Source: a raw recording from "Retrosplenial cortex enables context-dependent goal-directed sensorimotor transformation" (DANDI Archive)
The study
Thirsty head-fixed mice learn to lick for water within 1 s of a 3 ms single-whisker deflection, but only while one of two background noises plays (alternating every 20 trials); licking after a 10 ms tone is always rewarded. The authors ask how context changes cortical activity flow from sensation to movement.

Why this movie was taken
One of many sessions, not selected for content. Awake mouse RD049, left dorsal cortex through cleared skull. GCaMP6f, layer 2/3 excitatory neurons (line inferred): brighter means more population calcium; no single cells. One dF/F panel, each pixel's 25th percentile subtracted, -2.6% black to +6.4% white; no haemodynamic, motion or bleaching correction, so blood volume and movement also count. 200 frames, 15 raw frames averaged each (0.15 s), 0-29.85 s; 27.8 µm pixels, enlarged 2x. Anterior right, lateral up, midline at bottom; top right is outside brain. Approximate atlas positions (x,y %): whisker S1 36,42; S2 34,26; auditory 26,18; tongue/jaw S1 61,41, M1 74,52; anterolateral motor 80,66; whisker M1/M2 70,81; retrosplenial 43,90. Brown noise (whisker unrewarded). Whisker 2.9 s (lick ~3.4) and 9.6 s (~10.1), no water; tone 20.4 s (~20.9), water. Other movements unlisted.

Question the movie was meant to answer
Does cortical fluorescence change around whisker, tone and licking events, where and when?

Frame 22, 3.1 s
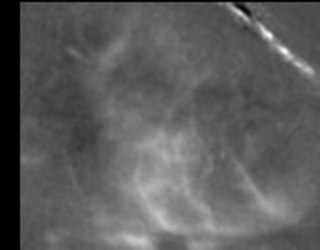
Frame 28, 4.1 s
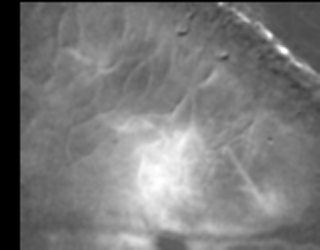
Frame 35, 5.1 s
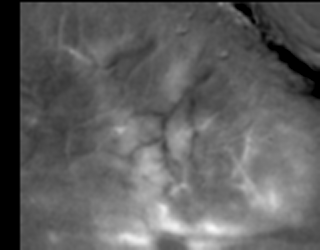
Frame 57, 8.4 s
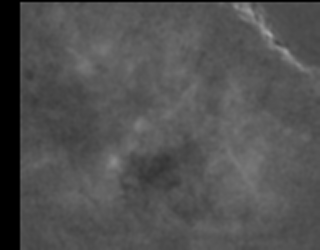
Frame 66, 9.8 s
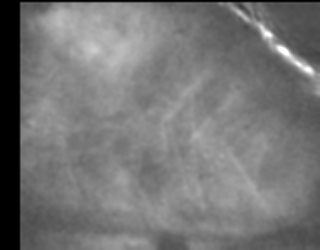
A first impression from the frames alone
A second vessel set, probably surface veins, reverses sign separately from the arterial tree. In the surges near 3.1, 9.9, 16.8 and 20.7 s the same midline-converging vessels brighten as whole lines, mostly without a clear dark partner. The straight frontal vessel is dark at 26.4-27.2 s and 29.9 s, and a posterior vessel also looks dark at 29.9 s. The arterial tree follows a different course: dark at 5.8, 11.6 and 22.5-23.9 s, bright at 28.8 s. Sideways displacement should give paired edges, whereas whole-line brightening suggests less blood in the vessel or an axial shift. The guess is that movement presses the brain toward the skull and partly empties surface veins, which refill afterwards. The midline surge would then be a mechanical and venous signal as much as a neuronal one.

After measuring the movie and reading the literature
Veins near midline brighten as mice respond
In all 14 licking trials checked, from four mice, large vein-like vessels brightened as whole lines within about half a second of the cue, also in two control mice without a calcium sensor, so the lines are not nerve-cell activity and most likely show veins briefly holding less blood.

What could not be tested comes first: without reflectance, raw frames, vessel diameter, axial position or pressure, neither the veins' identity nor the cause of their brightening is shown.

What is seen is a vessel-shaped brightening. In 4 of 4 surges of this movie the straight frontal and posterolateral vessels brighten along their whole length (+0.49 to +1.30%, random lines below 0.10), mostly symmetrically and, for the frontal vessel, as a net gain. Arteries barely move then and darken over the next 1-3 s; at frame 40 the frontal vessel is bright while arteries are dark. Later the frontal vessel is dark while arteries are bright. The traced posterior vessel does not pass at 29.9 s, and no dark phase follows each surge, so the observation is only partly confirmed.

The pattern repeats. One measurement across six clips finds the lead vein above chance in 14 of 14 licking trials from four mice, and in 0 of 6 trials without licks. Four of the 14 are in two GFP mice, where trees joining the midline light up, so the lines are not neuronal. Some traced lines never respond (PB191 'lat', RD042 'front'), and RD042 is weak.

The best reading is that draining veins briefly lose blood (0.7). Several results cut against a clean version. Outside the main movie, arteries shift early by up to about 0.25 in either direction, as much as RD042's veins do, and one doubtful PB192 line falls 0.57. In PB191 at 14.0 s dark flanks appear, as defocus or averaged jitter would give. An axial shift is therefore a live rival (0.2), and a squeeze by movement is inference (0.35).

The first reader's last step is not shown. Retrosplenial change is +0.8 to +4.8% in this GCaMP clip, against +0.0 to +0.7% in one GFP mouse's licking trial and about +1.5, -1 and +2.8% in the other's. The non-calcium part is real, variable and sometimes large; 'as much as neuronal' needs paired correction.

The source paper does not discuss vessels, and the Methods passages read describe no haemodynamic or motion correction; its averaged GFP control figure was unavailable. The phenomenon is already in print for locomotion: Eyre et al. saw midline draining veins lose haemoglobin before arteries filled (PMC11931294); Gao and Drew saw dural vessels constrict (PMC4181491); GFP changes at movement onset are known (PMC12119086). What is left as new is a task setting, and its overlap with an early medial signal.

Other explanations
1. Sideways shift: predicts bright-dark pairs. Present in addition (frame 40, small vessels, brain edge), but A is 0-0.25 against S 0.5-1.3 in the main lines. About 0.05 as the main cause.
2. Axial shift, defocus or tilt: predicts dark flanks, zero integral and equal effects on like vessels. Contradicted for the frontal line and most lead veins; partly matched in PB191 (flanks to -0.48 at 14.0 s; 'post' integrals -1 to +1). Bridging or dural veins lie at another depth, so not excluded. About 0.2.
3. Neuronal calcium along the lines: contradicted by 4/4 licking trials in two GFP mice. About 0.02.
4. Faster flow or an oxygenation change rather than volume: one wavelength cannot separate them. About 0.15, partly overlapping the best explanation.
5. 'The midline surge is as much mechanical/venous as neuronal': not shown. Retrosplenial region 0.15-0.6 s after cue or surge onset: +0.8 to +4.8% in RD049's main clip; PB192's licking trial +0.0 to +0.7%; PB191 +1.3 to +1.6, -0.7 to -1.2 and +2.6 to +2.9%. The third PB191 trial overlaps the GCaMP range, so a large non-calcium share cannot be dismissed; different mice make the ratio uncertain.

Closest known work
PMC11931294 (Eyre et al. 2025, opened): nearest, essentially the same phenomenon. Same: awake head-fixed mice; large midline draining veins and meningeal veins lose haemoglobin early at movement, before arteries gain it; constriction shown in one example session; pressure squeeze proposed, not tested. Differs: locomotion, haemoglobin spectroscopy, no GCaMP or GFP (they call for GCaMP work).
PMC4181491 (Gao & Drew 2014 abstract, opened): most dural vessels constrict in locomotion (-11.2%), all pial vessels dilate. Differs: two-photon diameter, locomotion. Their full paper PMC4764666 could not be opened.
PMC12119086 (2025, opened): GFP fluorescence changes at locomotion onset, including widefield, from haemodynamic occlusion; names licking as a strong driver of brain movement. Differs: V1 and ACC, no midline-vein map in the passages read.
Left as new: the licking-task setting and its appearance in uncorrected green fluorescence, in few trials.

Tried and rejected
Could raw-data handling make this? Averaging 15 frames (0.15 s) could turn back-and-forth jitter into a blur-like bright centre with dark flanks and zero integral; the lead lines mostly lack these, PB191 at 14.0 s partly has them. Averaging also limits onset timing. Percentile subtraction is a fixed offset per pixel and cancels in the before-after differences, but 'dark' at 26-30 s is relative to it; the step there is abrupt, not slow drift. A 30 s excerpt per session cannot give rates, and trials were few. Display clipping touches 0.7% of retrosplenial pixel-frames or less, but large arterial dark patches are clipped.
Rejected: automatic ridge count, insensitive. PB192 line C1 lies against a vein branch and moves at lag 0; reported as adverse, since this exclusion was after the fact. RD045 lines were traced from dark lines in its own frame 35 because no bright ones exist, so its veins may be misidentified.

